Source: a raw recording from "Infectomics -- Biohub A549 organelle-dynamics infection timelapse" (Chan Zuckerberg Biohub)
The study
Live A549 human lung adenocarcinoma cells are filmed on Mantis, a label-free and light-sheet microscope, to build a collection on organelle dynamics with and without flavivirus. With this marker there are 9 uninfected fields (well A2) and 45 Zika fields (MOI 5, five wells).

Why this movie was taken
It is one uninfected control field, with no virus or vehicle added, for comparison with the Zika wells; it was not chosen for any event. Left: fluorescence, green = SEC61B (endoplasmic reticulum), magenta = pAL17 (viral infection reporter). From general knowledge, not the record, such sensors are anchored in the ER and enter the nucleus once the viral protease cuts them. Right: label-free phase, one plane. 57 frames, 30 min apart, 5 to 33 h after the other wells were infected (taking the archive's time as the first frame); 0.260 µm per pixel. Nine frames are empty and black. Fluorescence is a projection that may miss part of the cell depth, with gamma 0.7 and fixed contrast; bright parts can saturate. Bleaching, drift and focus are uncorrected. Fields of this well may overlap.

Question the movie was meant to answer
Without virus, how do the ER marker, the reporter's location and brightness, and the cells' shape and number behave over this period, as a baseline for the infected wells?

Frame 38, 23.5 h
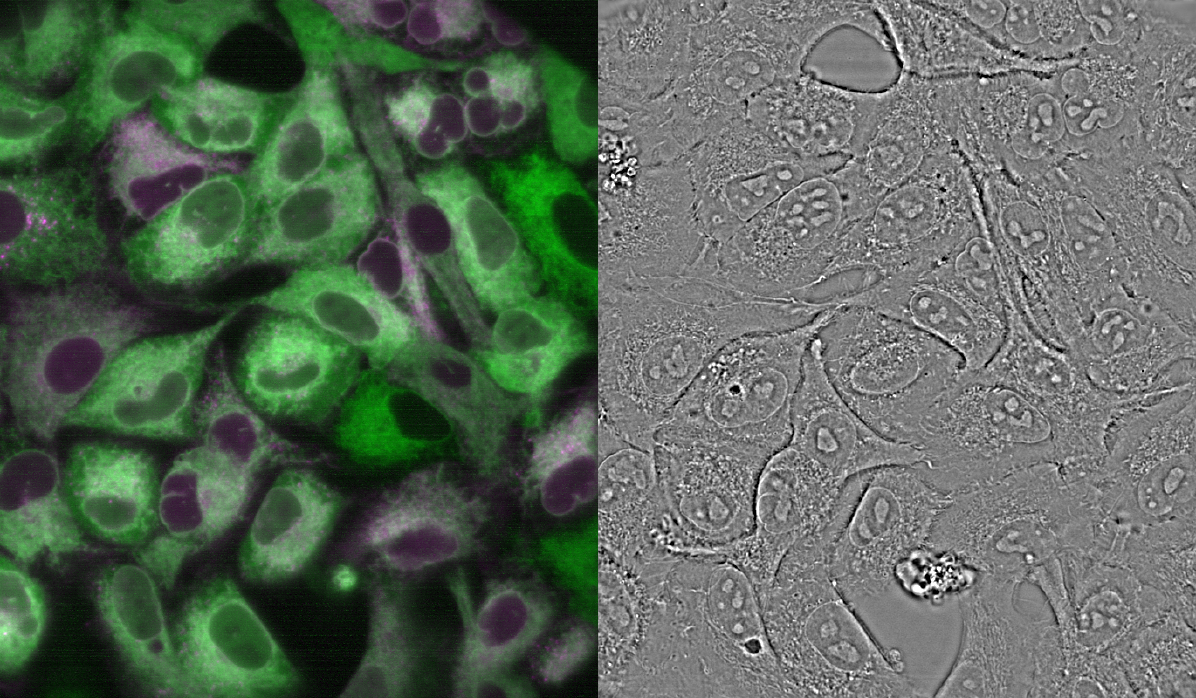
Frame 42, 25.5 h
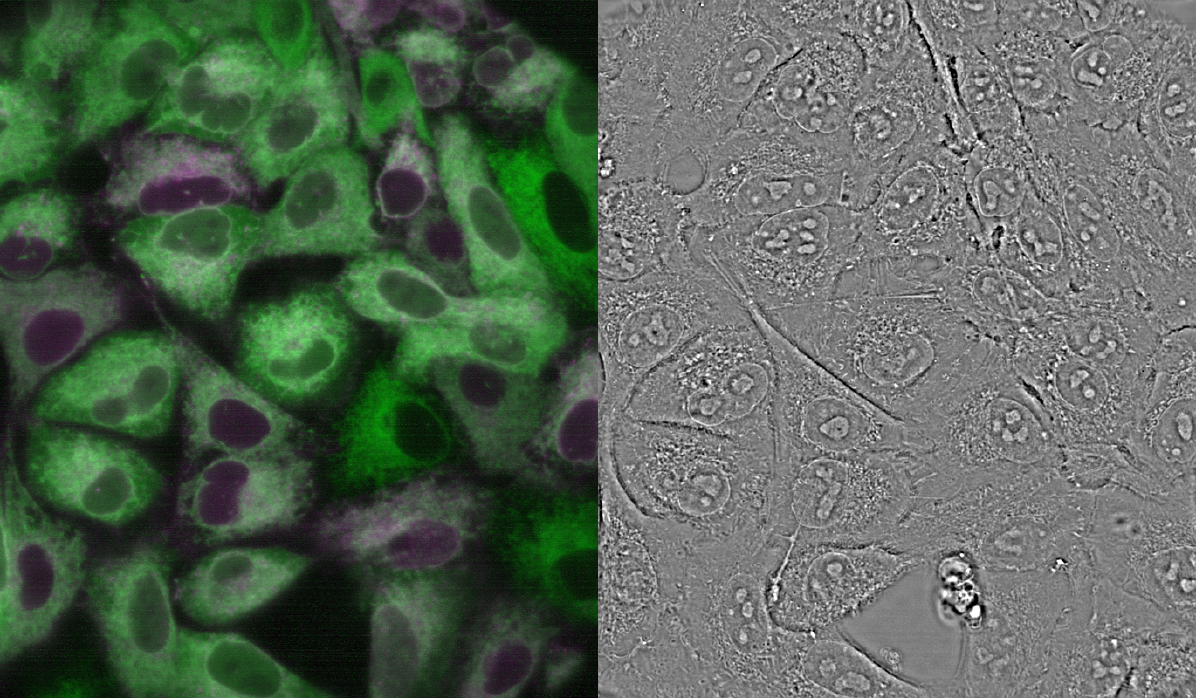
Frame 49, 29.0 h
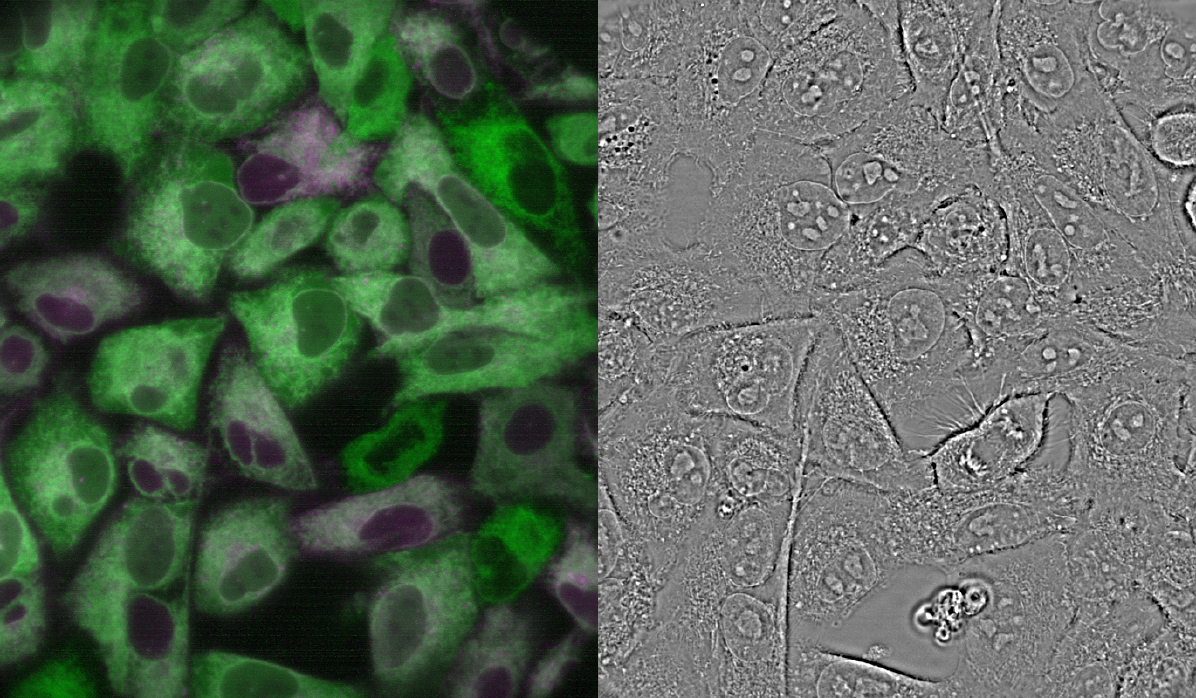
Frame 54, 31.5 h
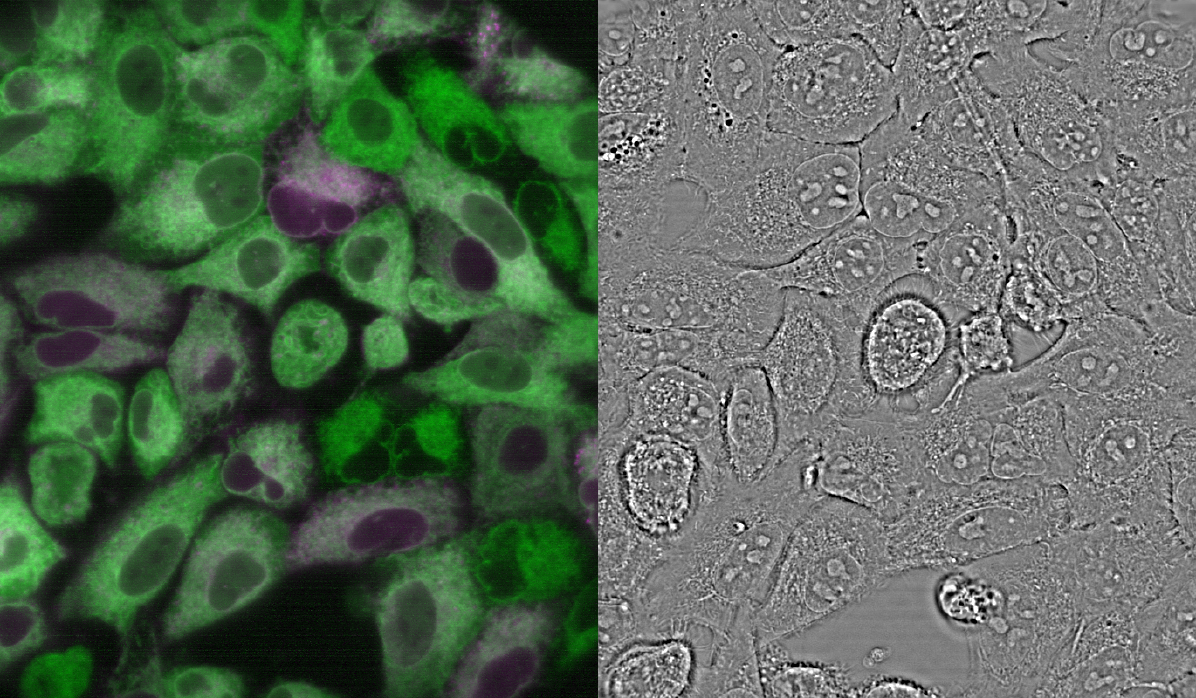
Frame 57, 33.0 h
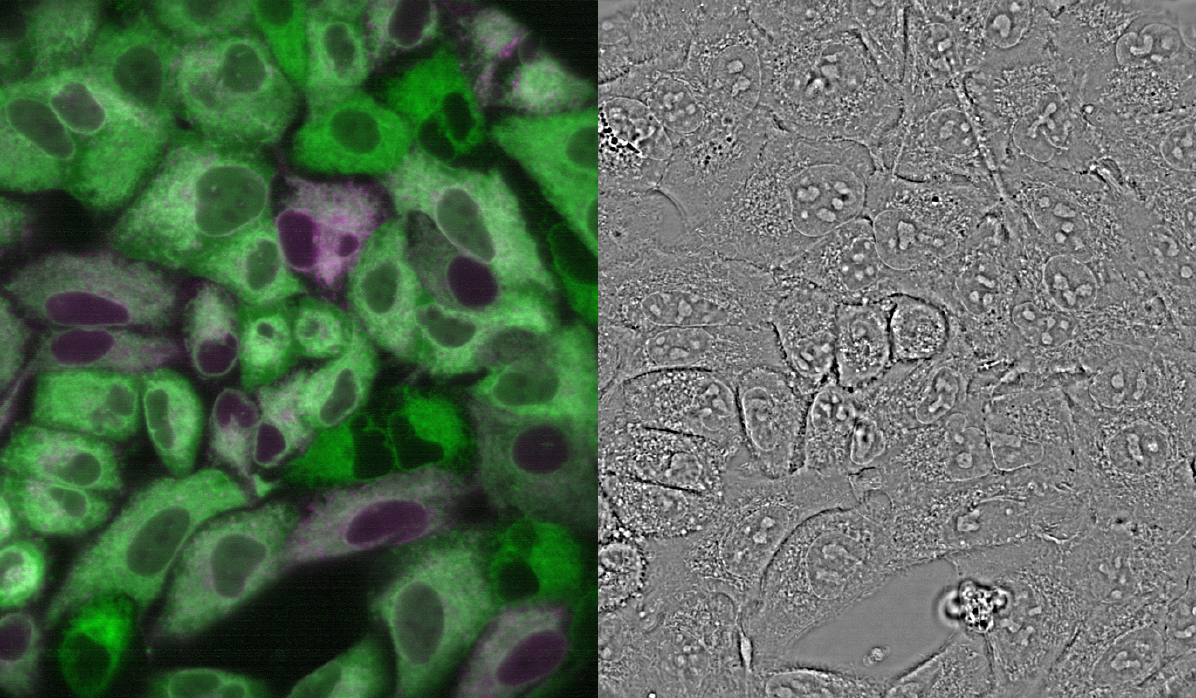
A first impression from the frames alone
A nucleus appears to split into one large and one small profile in interphase, without mitotic rounding. The frames show one long nucleus at 26.5-27.0 h, a folded one at 28.0 h, a single rounder one at 29.0 h and a deeply lobed one at 29.5-31.5 h. A SEC61B-bright neighbour pushes across the cell during this time. At 33.0 h a large and a small pAL17-positive profile stand apart, with bright cytoplasm between them. The cell never rounds and its pAL17 nuclear contrast is never lost in the sampled frames. Interphase nuclei are usually remodelled without being divided, so if the profiles are truly separate, this would be mechanically driven nuclear budding or fission. A thin connecting bridge outside the projection is the main alternative.

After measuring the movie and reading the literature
Apparent nuclear split is probably one lobed nucleus
One cell nucleus that seems to split into a large and a small piece without cell division is more likely still a single two-lobed nucleus, because the label-free image shows nuclear material where the fluorescence shows a gap.

The deciding test, a z-stack or chromatin label, is not available, so a physical join is inferred. The evidence is one cell, filmed twice.

What is seen. The fluorescence sequence described is real: a long nucleus, a waisted one, a rounder one, a notched one, and from frame 56 a large and a small dark hole with bright cytoplasm between them (about 118 and 21 µm2 at the end). The cell stays flat and the nuclear outline is present in 12 of 12 frames from 46 to 57, which makes a missed mitosis very unlikely.

Could the projection have produced it? Yes. A dark hole marks where little ER signal lies in the projection, which may miss part of the depth. The same nucleus shows this at frame 49: one round hole in fluorescence, a second lobe still present in phase, and that lobe back in fluorescence half an hour later. A neighbour nucleus at frame 53 has a hole of 84 µm2 inside a phase oval of 120 µm2.

At the split itself, the phase outline covers 205-225 µm2 while the holes fall from 78% to about two thirds of it; the second acquisition gives 199-227 µm2 and 77% to about 70%. The outline was drawn by eye as one body, so this shows covered nuclear area, not a join. More telling, at frames 55-56 smooth nuclear texture and a nucleolus lie within the fluorescence gap.

What went against it. A ridge-barrier measure between the lobes should be low if joined. It parts the target from two truly separate nuclei only at the finest scale (4.8-7.0 or less against 8.0-9.8); at coarser scales they overlap, and in the second acquisition it rises after frame 54 (5.2 to 6.6-7.6). At frame 57 the waist outline is broken. The texture measure was intermediate. A narrow neck, or even separation, is therefore not excluded.

The proposed cause is untested and fits poorly in time: the SEC61B-bright neighbour lies across the cell mainly at frames 50-53 and has drawn back before the holes part.

Conclusion. Most likely (about 80%) this is one bilobed nucleus with its waist hidden by ER-rich cytoplasm; a narrow neck is about 11% and true fission about 6%. The nearest paper opened, PMC13650492, already reports reversible nuclear folding under crowding, so nothing biological is left as new. For this movie, the lesson is to check phase before counting ER-negative holes as nuclei.

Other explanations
(a) Joined only by a narrow neck or thread, about 11%. For: broken waist outline at f57, barrier rising after f54. Against: broad smooth region at f55-56.
(b) True interphase fission or budding, about 6%. For: two holes, no rounding in 12 of 12 frames, same barrier data. Against: nucleolus in the gap at f55-56; covering demonstrated in this same nucleus at f49. The proposed push by the green neighbour fits poorly: it overlaps the cell mainly at f50-53 and has drawn back by f54-57. No force was measured.
(c) Small profile from an overlapping cell, about 1%: the lobe is followed from f50 with the same reporter tint and nucleolus.
(d) Missed mitosis, about 1%: envelope and nucleoli in every 30-min frame.
(e) Vacuole or droplet, about 1%: the fov1 example is strongly dark in phase with a bright rim; the small profile is not.

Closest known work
Nearest, opened at passages: PMC13650492, nuclear folds in epithelial lines are transient and reversible, appear as neighbours press close and persist at high density. Same: folding of an undivided nucleus in a crowded layer. Differs: lamin B1 wrinkles in MCF10A/RPE1, no apparent split. Left as new here: nothing biological.
PMC12863304 (opened): paclitaxel deforms nuclei in interphase, but multiple micronuclei always arose after division, never in interphase. Differs: drug-treated.
PMC3206950 (opened): interphase budding through lamina breaks, with blebbing and a chromatin stalk. Differs: small lamin-negative buds in blebs, within minutes, COLO 320DM cells.
PMC10858565 (opened): claims 'amitosis' in tumour cultures and cisplatin-treated A549. Differs: drug-treated, whole-cell division.
PMC11394378, PMC1664585, PMC11647624: search openings only.

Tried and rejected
Fixed green threshold (<60): hole merged with extracellular dark at f54, so a per-nucleus midpoint was used. Local phase texture in the covered zone (median SD 28, 23, 27) lay between the hole (19-21) and cytoplasm (30-37): not decisive. Ridge barrier repeated with 9 seed positions, 3 scales and a second acquisition: separates from controls only at the finest scale, overlaps at the others. My earlier reading that it clearly separated f55-56 is withdrawn. Mother-daughter lineage was taken from the first reader and not re-tracked.

